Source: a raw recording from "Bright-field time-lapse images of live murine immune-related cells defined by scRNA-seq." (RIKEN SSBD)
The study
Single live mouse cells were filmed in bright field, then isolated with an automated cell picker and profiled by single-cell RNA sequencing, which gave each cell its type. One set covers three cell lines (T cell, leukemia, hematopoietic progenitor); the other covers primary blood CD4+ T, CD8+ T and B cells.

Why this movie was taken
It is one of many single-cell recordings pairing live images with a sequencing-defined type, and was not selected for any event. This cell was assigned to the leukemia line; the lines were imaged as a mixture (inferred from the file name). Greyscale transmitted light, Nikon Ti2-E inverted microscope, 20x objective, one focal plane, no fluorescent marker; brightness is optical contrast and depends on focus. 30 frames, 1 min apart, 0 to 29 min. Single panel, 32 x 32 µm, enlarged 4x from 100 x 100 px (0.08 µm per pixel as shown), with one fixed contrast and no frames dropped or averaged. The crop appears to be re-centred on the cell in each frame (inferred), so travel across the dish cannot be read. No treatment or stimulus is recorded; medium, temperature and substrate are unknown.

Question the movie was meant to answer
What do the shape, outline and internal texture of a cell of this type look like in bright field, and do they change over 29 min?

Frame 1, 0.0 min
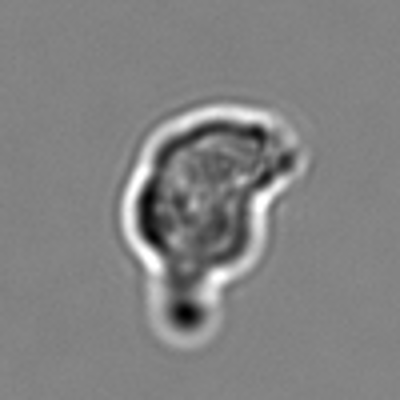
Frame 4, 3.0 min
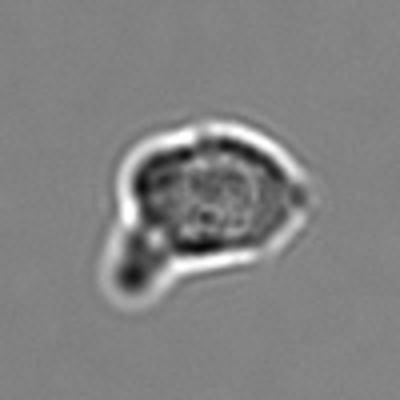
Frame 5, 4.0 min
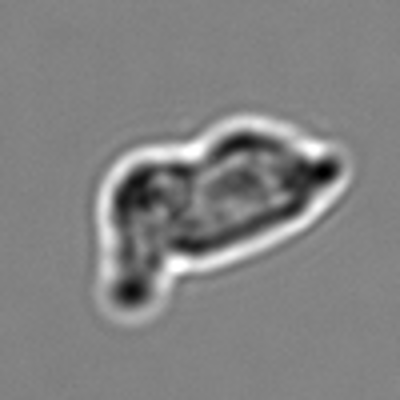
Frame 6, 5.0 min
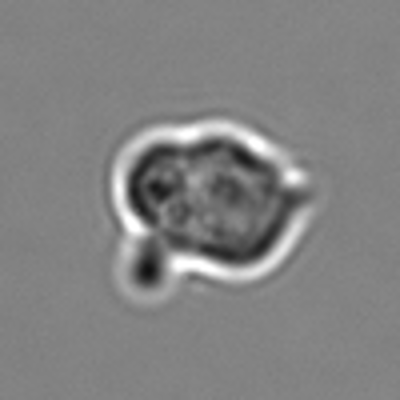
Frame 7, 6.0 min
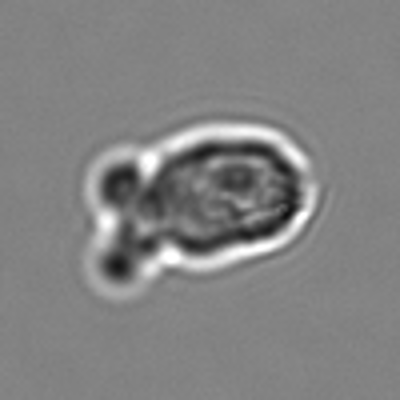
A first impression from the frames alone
Tail bearing follows a ramp-and-reset pattern inside a limited sector. Seen: the knob turns clockwise (as displayed) by about 110° from 0 to 11 min, is set back at 12-15 min, turns clockwise again until 19 min, is set back at 21 min, then turns clockwise a third time until about 25 min. Both setbacks start after a similar bearing is reached, and by eye all knob positions fall within roughly 140° of the circle. The notes treat the turn and jumps separately and do not point out the repeated sawtooth or the unused sector. Inference: possible causes are torsional winding and release about a weak or tethered attachment, a tail site that drifts until a new one replaces it, an intrinsic turning bias with pole reassignment, or a fixed external bias such as drift, flow or a neighbour. Two resets in one cell could be chance, and successive frames are correlated.

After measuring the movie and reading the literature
A cell's tail turns, resets, turns again
In one crawling mouse leukemia cell the rear knob turned mostly clockwise and was twice set back anticlockwise, staying within 135° of the circle, but none of the three other tailed cells measured showed this, so it may be no more than one cell changing its heading by chance.

Not run, because the data do not allow it: many cells of the line, uncropped fields, faster sampling, a rear marker. Run and against a general rule: the pattern is present in 1 of 4 tailed cells measured, absent in the other 3 (2 leukemia, 1 progenitor).

A crawling leukocyte usually has a ruffled front and a rear knob, the uropod. This cell looks like that, though the identity is inferred from shape.

Seen: the knob turns clockwise from 260° to 149° in 11 min, is back near 213° by 13 min, turns clockwise from 233° to 143° at 19 min, jumps from 152° to 277° at 21 min, and turns clockwise to 213° by 25 min, then levels off. It occupies 135°, and both set-backs start near 150°. Six degrees of added jitter leaves the pattern intact in 94% of trials. Re-centring cannot rotate an image, so the crop did not make it.

What turns? The body's long axis, measured without the knob, lies 15° from the tail axis on average. It repeats the first two ramps and the first set-back, so most of the bearing is whole-cell orientation. The second set-back is different: the axis goes on clockwise by 37° while the knob changes ends. That suggests front and rear swapped, but since the axis is known only modulo 180°, a 143° rotation is equally allowed.

Against a rule, the two other tailed leukemia cells stay within 93° and 123° with mixed turning signs, and the progenitor's knob goes 217° the other way. A limited sector is thus ordinary in these cells; ramp and reset is not. The only cell with a visible trailing fibre shows no winding.

Chance is the simplest account but is not proven. Walks from this cell's own steps produce the strict pattern in at most 0.6% of runs, a figure that counts against me, although the criteria came after the observation. Clockwise excess over all steps is not significant (P = 0.06-0.11) and becomes so only once the jumps are removed. Front position did not predict the next tail step.

Nearest known work, opened, is PMC2358978: freely crawling amoebae with large heading swings but equal left and right turns. What is left as new is the description of a single cell. The record says nothing on turning. Cause and mechanism are untested, and I claim nothing beyond this cell.

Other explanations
1. Change of tail site or pole swap (a mechanism for a set-back, compatible with the best explanation): about 50% for at least one set-back. For: at set-back 2 the body axis shows no reset. It continues clockwise, -37° in that minute and -120° from frame 21 to 26, while the knob changes ends, with the front at 126° near the former tail at 152°. Against: the axis is known only modulo 180°, so +143° whole-body rotation fits too; set-back 1 does appear in the axis; a second lobe also appears in frame 7 with no reset.
2. Intrinsic clockwise bias with pole reassignment: about 10%. For: residual drift after removing jumps, axis ramps. Against: mixed or opposite sign in 3 of 3 other tailed cells.
3. External bias (flow, gradient, neighbour): about 12%. For: the tails of the leukemia cells spend much of the time in the left half or upper left. Against: plate11_57 begins pointing up and up-right (75°, 38°), plates differ, neither shows a sawtooth. Not testable in crops.
4. Torsional winding about a tether: about 3%. No fibre is seen here; the one cell with a trailing fibre, plate13_42, has no ramp-reset. One fibre-bearing cell is weak evidence.
5. Artefact (see tried_and_rejected): about 3%.
6. Front steers, tail follows: not supported. Front offset by eye, unblinded, did not predict the next tail step (rho -0.10, P = 0.65, n = 22).

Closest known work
Nearest: PMC2358978 (opened at passages). Free Dictyostelium and Polysphondylium cells followed by cumulative heading angle. Same: oscillations and large rises and falls of heading without external cues. Differs: left and right turns equally frequent and tending to alternate (factor 2.1); track heading, not tail bearing. Left as new: only a description of one mouse leukemia cell with mostly one-way ramps and two opposite set-backs.
PMC3110194 (opened at passages): zigzag turning in microglia and a model cell. Differs: alternation, whereas lag-1 step correlation here is 0.07-0.18.
PMC2808253 (opened at passages): stable uropod dictates the migration axis in T cells (CCRF-CEM); microtubule loss gives frequent turning and transient uropods. Differs: drug treatment, no bearing series.
PMC9763939 (opened at passages): B-cell leukemia lines with pronounced uropods under confinement. Differs: tracks and vesicles, no sawtooth.
PMC8595366 (abstract only): multi-step repolarisation and reversal of neutrophil-like cells. Differs: optogenetic stimulus in channels.
No ramp-and-reset of tail bearing was found in ten searches; weak evidence of absence.

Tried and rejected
Could the processing have made it? Re-centring shifts the image but does not rotate it, and bearing is taken relative to the body, so the crop cannot give a sawtooth in angle. Enlargement and fixed contrast cannot either; no frames were averaged or dropped. What could mislead: 1-min sampling hides the path of the jumps; one focal plane may hide a knob (frame 15); a two-dimensional view of a cell rolling in depth could change the bearing.
- Automatic front detection: visibly misses the ruffled end, 59° off on average; discarded with its null correlations.
- Automatic darkest-point picks failed in frames 3, 5, 13, 15 and 16; replaced by hand, frame 15 omitted.
- By-eye front offset: no relation to the next tail step.
- Body-axis offset against the next tail step: rho -0.47, P = 0.04, n about 20, one of several tests with shared terms and modulo-180° axis; not relied on, but it does not support following.
- Upper instead of lower lobe in frame 13: same sector; set-back 1 becomes 57° at frame 14.
- Comparison-cell knobs were entered by eye, progenitor body centres too, and plate11_57's body is cut by the crop in many frames. With 6° jitter the strict pattern never appears in them, though the loose one appears in 43% (plate13_42) and 11% (plate11_57) of trials, so the loose score is uninformative.
- Progenitor after frame 24 has no clear knob; left out.
- Axis change between frames 14 and 15 (+82°) is near the 90° ambiguity, so set-back 1 in the axis is not secure.

